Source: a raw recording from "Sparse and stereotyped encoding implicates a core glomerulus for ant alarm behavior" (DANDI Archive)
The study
The authors image odour-evoked calcium signals in the antennal lobe, the brain's first smell centre, of living clonal raider ants (Ooceraea biroi). They ask how alarm pheromones are represented across its glomeruli and how alike this is between individuals.

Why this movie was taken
It is one of many recordings in which ants received alarm pheromones, general odorants or paraffin oil (negative control); this ant belongs to the unilateral alarm pheromone set. It was not chosen for what it shows and may be uneventful. A worker 98-104 days into adulthood (ObirOrco-QF2, 15xQUAS-GCaMP6s, ie1-DsRed) received 0.75% 4-methyl-3-hexanol from 2.3 to 7.3 s. GCaMP6s in olfactory sensory neuron axons brightens as calcium rises. Right antennal lobe; up is lateral, right anterior, though the picture may be rotated or mirrored. Two-photon, 40 volumes about 1.2 s apart, 0-47.18 s, 0.385 µm per pixel. Both panels combine 8 of 33 planes (35-140 µm deep), corrected for sideways shifts only. Left: fluorescence, dim planes brightened. Right: largest dF/F among planes against the first two volumes, black 0% or less, white +150%; falls are not shown, and movement or depth drift can cause speckle, patches or bright edges. Bleaching is uncorrected.

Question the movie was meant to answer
Does fluorescence in the antennal lobe change around the odour pulse and, if so, where, when and for how long?

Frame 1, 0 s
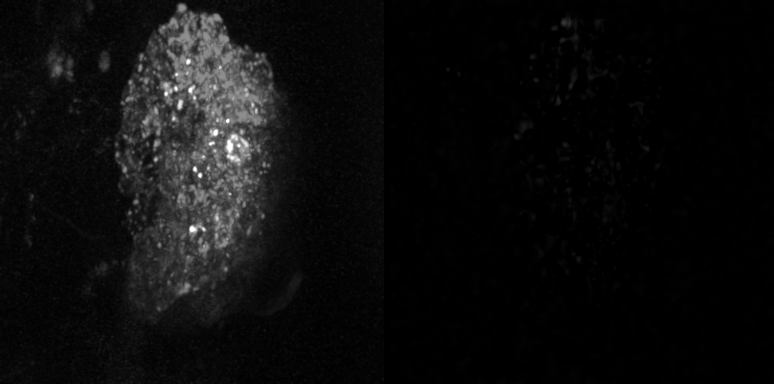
The right antennal lobe is at rest, before the odour arrives. What glows here is the incoming side of the smell centre: axons of olfactory sensory neurons, whose cell bodies sit in the antenna. In insects, neurons sharing an odorant receptor generally converge on the same glomerulus, and ants have hundreds of these. When an odorant opens receptor-Orco channels, the neuron depolarises and fires; spikes reaching its terminals admit calcium and release transmitter onto projection neurons and local interneurons. GCaMP6s reports that calcium, so this movie reads the lobe's input, not its output. At 2.3 s the alarm pheromone 4-methyl-3-hexanol will test which glomeruli receive that input.

For now, the axons fill an elongated lobe with uneven resting fluorescence: dense arbors toward one end, scattered bright puncta, and one ring of bright spots that may be terminals around a glomerulus's rim. These differences probably mix axon density, sensor level and resting calcium, so a bright spot need not be an active one. The surrounding tissue is mostly dark, as expected if few other cells carry the sensor. The dF/F map holds only faint speckle, but this volume is part of its own baseline, so it cannot rule out spontaneous activity.

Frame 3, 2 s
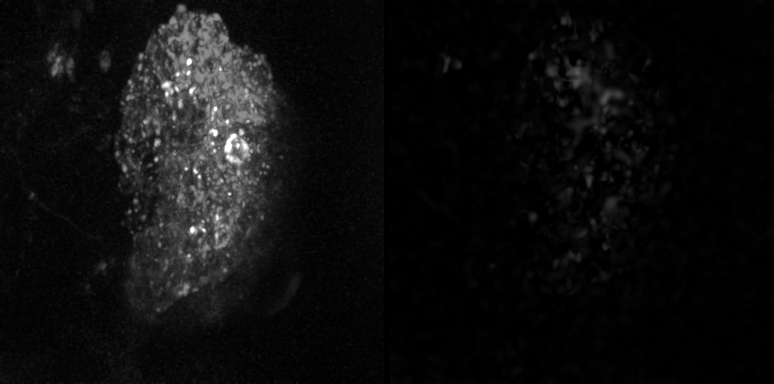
The lobe shows no clear odour response yet; at most, input to a few glomeruli may be starting to rise. By frame timing this volume starts at about 2.4 s, just after the valve opens, so odour still has to reach the antenna, open its receptors and send spikes to the axon terminals, and GCaMP6s adds its own lag. Weak, diffuse dF/F patches now lie in the densely innervated end of the lobe, with fainter speckle along its length.

Tissue movement is a strong rival explanation. The ring of terminals has sharpened from separate spots into a nearly continuous rim, and a thin fibre outside the lobe has become clearer, which suggests a slight shift in depth, perhaps from the ant moving. This is also the first volume outside the baseline, so some extra speckle is expected. A true response should strengthen in the same glomerulus-sized patches over the next volumes.

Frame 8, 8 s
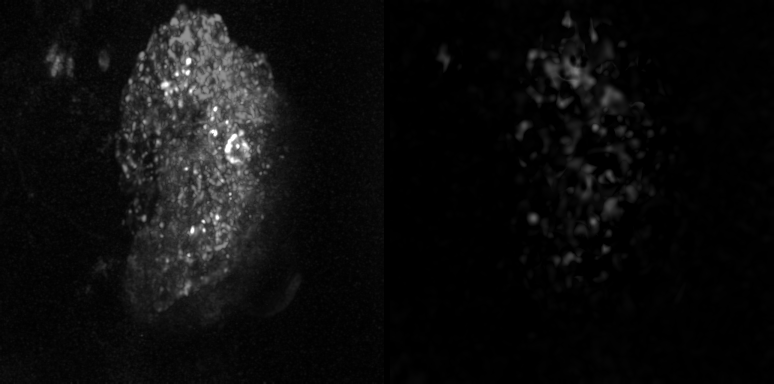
The lobe does not yet show a clear odour-locked response. Its dF/F jumps in the 2 s volume, which starts as the valve opens, peaks at about 4 s, then holds a little lower through the pulse without spreading to new sites. The brightest areas, in the densely innervated end, stay modest, and scattered spots along the lobe persist. Odour-driven calcium entry would have to be almost immediate to fit this start. In recordings of other ants made the same way, a single filled glomerulus begins to brighten only about 5-6 s after the nominal onset. The lobe's average fluorescence does not rise at all; it falls by about 7% between 2 and 8 s, probably through bleaching, so signal is being rearranged more than added.

A lasting depth shift explains the pattern better. Many changes are small crescents and edges rather than filled glomeruli, and a structure outside the lobe also reads positive. The ring of terminals has become thinner and less complete by 8 s, and the outside fibre has faded. One broad patch near the dense end fluctuates instead of climbing steadily. My earlier test was too lenient, because displaced tissue can also produce strengthening, persistent patches. No glomerulus-sized patch is yet emerging at the delay seen in other ants.

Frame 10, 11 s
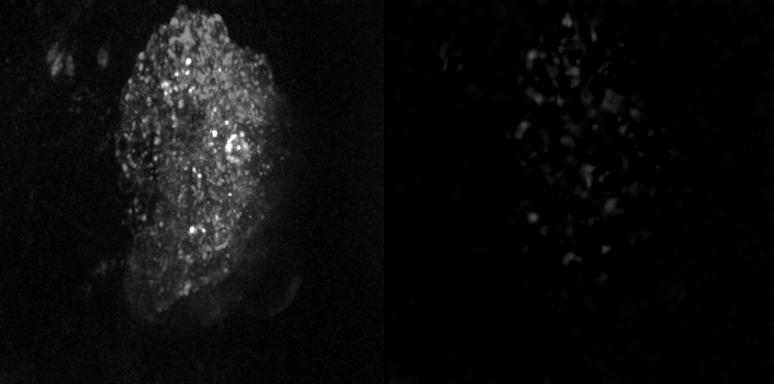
The sensory axons lose much of their apparent signal, but the timing suggests the lobe moved part of the way back toward its starting depth rather than calcium clearing from terminals. The dF/F pattern barely changes between 8 and 10 s, then drops by more than half across the lobe within a single volume, more than 3 s after the odour ended. Terminals pumping out calcium after firing stops should fade more gradually through GCaMP6s; in other ants recorded this way, glomerular signals outlast the pulse and decline over 10 s or more.

Anatomy changes in that same step: the ring of terminals breaks up again, closer to its resting look, and the structure outside the lobe also loses signal. The decline is therefore confounded by movement too.

A filled patch near the dense end weakens but persists, as does a round spot at the lobe's edge. Weak lingering calcium there is possible, but incomplete realignment could equally explain them.

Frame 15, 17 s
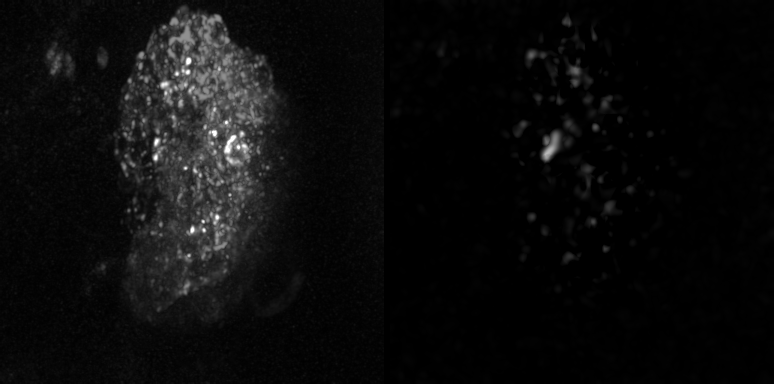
One small group of sensory axon terminals now probably carries more calcium, but whether the alarm pheromone caused it is unclear. An elongated patch inside the lobe, toward one long side, appears at 12 s, almost 5 s after the pulse ended. It brightens to about +75% dF/F by 15 s, then holds through 17 s. A streak of terminals there also brightens in the fluorescence view, to about twice its earlier level relative to the rest of the lobe. The start is late, about 10 s after the nominal onset; in other ants recorded this way, responding glomeruli begin after 5-6 s and keep rising past the pulse. A delayed response is therefore possible, beside spontaneous firing in one receptor class or odour lingering at the antenna. GCaMP6s decay alone could not cause a new rise.

The surrounding speckle dips at 12 s, returns at 13 s and keeps fluctuating, and the structure outside the lobe, which dipped at 11 s, brightens again by 13 s. The lobe has therefore not settled back at its starting depth. The patch outlasts those swings, and when it first appears the axons around it look almost the same as one volume earlier. Both points favour local calcium entry, although a small local distortion cannot be fully excluded.

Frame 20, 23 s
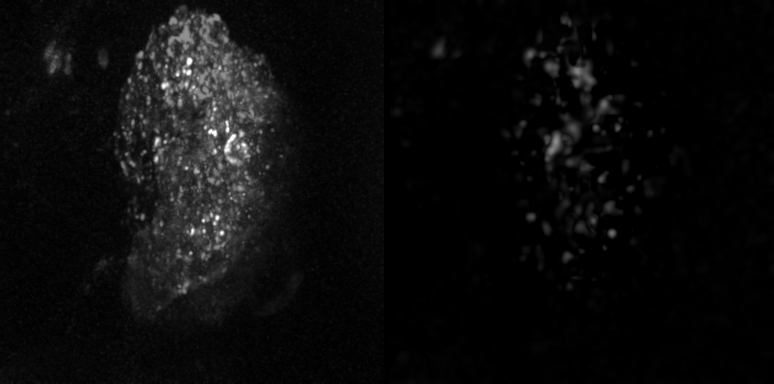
The late-active group of sensory terminals is now probably clearing its calcium. The elongated patch inside the lobe peaks at about 18 s, then fades steadily through 23 s without disappearing, and its streak of terminals dims too. A gradual decline over several volumes, slower than GCaMP6s alone should impose, fits firing that tapers off while calcium is pumped out. Bleaching alone would be unlikely to produce this rise and fall.

The rest of the lobe does the opposite: weak dF/F spots spread and strengthen at 22-23 s. That opposition favours local calcium for the patch, although tissue sliding out of a sampled plane could also dim it. The wider rise looks more like renewed movement, because the structure outside the lobe brightens again at 23 s and the ring of terminals thins to a crescent.

A rounded patch near the dense end stands out by 21 s, but it is not a new event. A similar weak signal lay at that site up to 10 s and came and went with the surrounding spots, so it follows tissue position better than the alarm pheromone.

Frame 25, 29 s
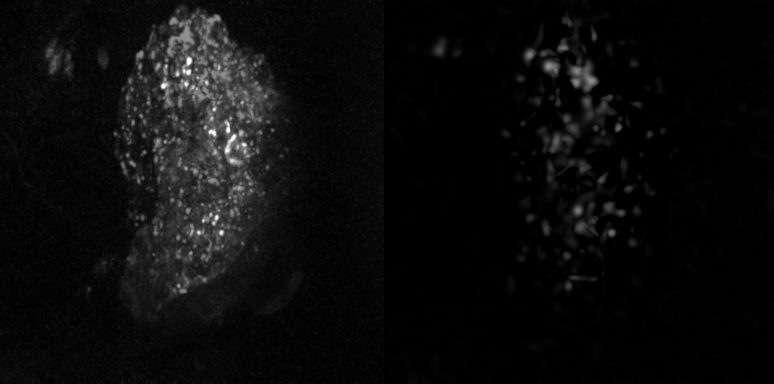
The sensory axons show no new response that can be tied to the odour; the lobe probably shifts in depth again while the late-active terminals finish quieting. Weak dF/F spots fade across the lobe at 24-25 s, then return together at 27 s and largely hold through 29 s. Different receptor classes would need a shared drive to rise at once. Displacement is simpler: the ring of terminals fills out at 25 s and thins back to a bright crescent by 27 s, and a fine line appears near the far end at 28-29 s. The structure outside the lobe does not rise with the spots, however, so the shift may be uneven, and broad spontaneous input cannot be excluded.

The elongated patch keeps dimming, to about a quarter above its resting level, until it barely stands out from its neighbours, consistent with calcium clearance. The rounded patch near the dense end nearly disappears at 25 s and returns with the other spots, which further supports movement there.

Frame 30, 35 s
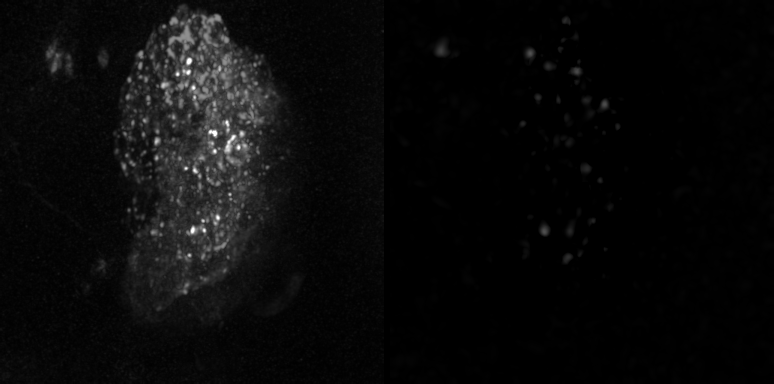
The sensory axons probably did not all fall silent at once; the lobe most likely slipped part of the way back toward its starting depth. Through 34 s the same dF/F spots weaken and strengthen together, peaking again at 34 s, then almost all collapse within one volume. Calcium extrusion and GCaMP6s unbinding would usually leave a more gradual tail, and many receptor classes would have to stop firing together.

Anatomy changes in that same step, the sharpest of the movie so far: the ring of terminals turns from a crescent into separate spots, and a curved cluster reappears farther down the lobe. As at 11 s, the tissue moves nearer to its resting look, but only partly, and it does not come to the same position. Slow drift interrupted by abrupt slips fits better than a switch between two fixed positions; muscle or gut movement could cause the slips. The structure outside the lobe keeps its signal, so realignment is uneven.

The rounded patch near the dense end falls to a small remnant, further supporting movement. The late-active elongated patch no longer stands out, consistent with cleared calcium. Nothing here is tied to the alarm pheromone.

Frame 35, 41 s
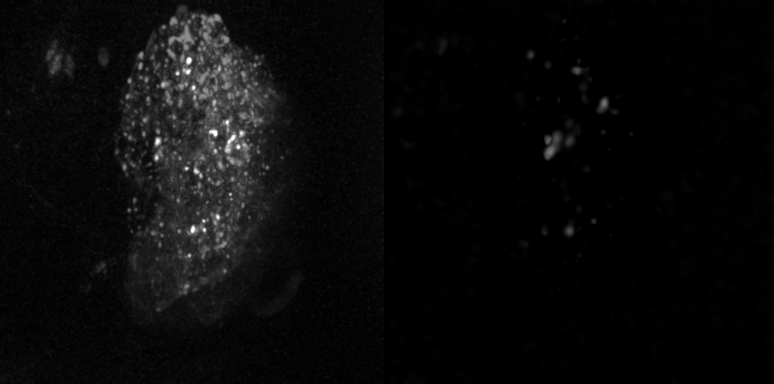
A group of sensory axon terminals probably takes up calcium again, about 29 s after the pulse ended and with no odour being delivered. The elongated patch that rose at 12 s reappears at the same site at 36 s, strengthens to about +45% dF/F by 40 s and eases slightly at 41 s, while its streak of terminals brightens in the fluorescence view. A gradual rise fits accumulating calcium better than a single jump in depth. Its return makes a delayed pheromone response less likely and spontaneous firing, perhaps in one receptor class, more likely.

Both rises begin just after the lobe's wider signal collapses, so tissue position had to be considered. It does not explain this rise well: between 35 and 41 s the axons around the patch keep nearly the same arrangement while the patch itself gains about half in brightness. The structure outside the lobe also fluctuates without the patch following.

A round spot farther down the lobe rises with the patch from 36 s, and a smaller spot near the lobe's opposite side strengthens through 41 s. These sites also changed with the lobe's earlier shifts, so slow drift could explain them.

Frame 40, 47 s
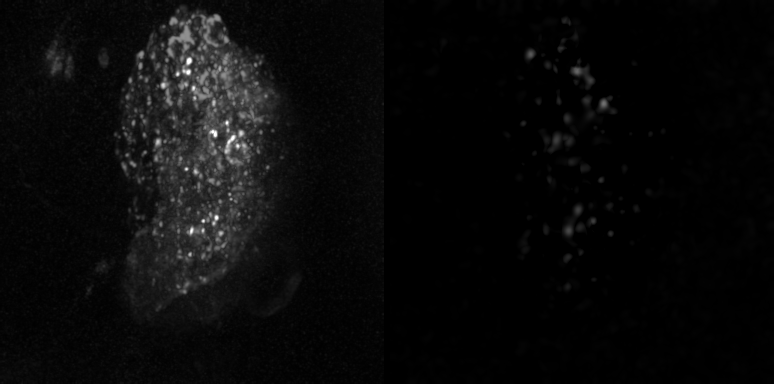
The late-active sensory terminals are quieting again. The elongated patch fades from 42 s until it barely outshines its neighbours at 47 s, and its streak of terminals dims, at about the same slow pace as after its first rise. Gradual calcium clearance as firing tapers would fit. Weak dF/F spots spread across the lobe meanwhile, as they did when the patch first faded, so movement may contribute to the fall. But the patch was bright and dim at times when the axons around it looked closely alike, which movement alone does not explain. The spot near the lobe's opposite side peaks at 44 s, then declines, and remains ambiguous because it also followed the lobe's earlier shifts.

The wider signal collapses at 11 and 35 s, and the patch rises just after each, about 24 s apart. Two rounds cannot establish a rhythm or show whether the slips and the firing are linked. Slow muscle or gut movement could produce the slips, and the early rise during the pulse probably belongs to the same movement. The movie therefore ends without a clear odour-locked response, though a weak one, or one in unsampled planes, could be missed.

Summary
Olfactory sensory neurons carry odour information from the antenna into the antennal lobe, where their axon terminals synapse within glomeruli. Spikes admit calcium there, and GCaMP6s reports it, so the movie reads the lobe's input. At rest (0 s), the axons fill the lobe unevenly. Weak, scattered dF/F rises appear already in the 2 s volume, as the alarm pheromone pulse begins, peak at about 4 s and hold to about 10 s, while the lobe's average fluorescence does not rise. They collapse within one volume at 11 s, when the ring of terminals also changes form, which suggests movement in depth more than calcium clearance. Further spots spread by 22-23 s, fluctuate, and collapse at 35 s, again with a change in anatomy. Average fluorescence falls by more than a quarter over the movie, probably mostly through bleaching. One elongated patch follows a different course: it rises from 12 s to about +80% at 18 s, fades until 35 s, rises again from 36 s to about +45% and fades after 41 s. It brightens and dims while the axons around it look much the same, so calcium in one group of terminals is the better explanation, though local movement is not excluded.

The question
The movie answers this only partly. Measured dF/F does change around the pulse: weak spots across much of the lobe, strongest in its densely innervated end, rise from the 2 s volume and last until about 10 s (8 s frame). I do not call this an odour response. The rise starts as the valve opens, whereas in recordings of two other ants given alarm pheromones (one the same compound and dose) a single filled glomerulus brightens only from about 7-8 s and stays bright past 20 s. No such glomerulus appears here at that delay. The spots are mostly small crescents and edges, a structure outside the lobe also reads positive, and comparable patterns return without odour (23 s frame) and collapse abruptly (35 s frame). The elongated patch starts about 10 s after the nominal onset, later than those responses, and recurs near 36 s, so it is not clearly odour-locked, although a delayed first response cannot be ruled out. Alarm pheromones activate only a few of the roughly 500 glomeruli in this species [PMC11265976], so a weak response, or one in unsampled planes, remains possible.

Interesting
1. The elongated patch rises and fades twice, about 24 s apart, each time decaying over roughly 10 s or more. It is probably calcium, perhaps from spontaneous firing in one receptor class; confidence is moderate. In another trial of this ant with the same odour, terminals apparently at this site were already about twice as bright as their neighbours before the pulse, which fits activity independent of odour, though depth may differ between trials. Long recordings without odour, full-depth motion correction and a calcium-independent marker in the same axons would test this.

2. The lobe drifts slowly and slips partly back at 11 and 35 s, without returning to the same position each time. Muscle or gut movement could drive this. I am fairly confident of movement, but not of a rhythm or its source. Longer recordings tracking lobe depth alongside gut and muscle motion would show whether they are coupled.

3. Bright terminals form a ring, complete or partial depending on the volume, and a similar ring shows in another trial of this ant. They may surround a glomerulus whose sensory input is concentrated at its rim, as honeybee sensory axons are mainly restricted to the outer regions of glomeruli [PMC4148592]; confidence is low to moderate, since one ring in combined planes could mislead. High-resolution stacks with sensory axons and synapses co-labelled would test it.

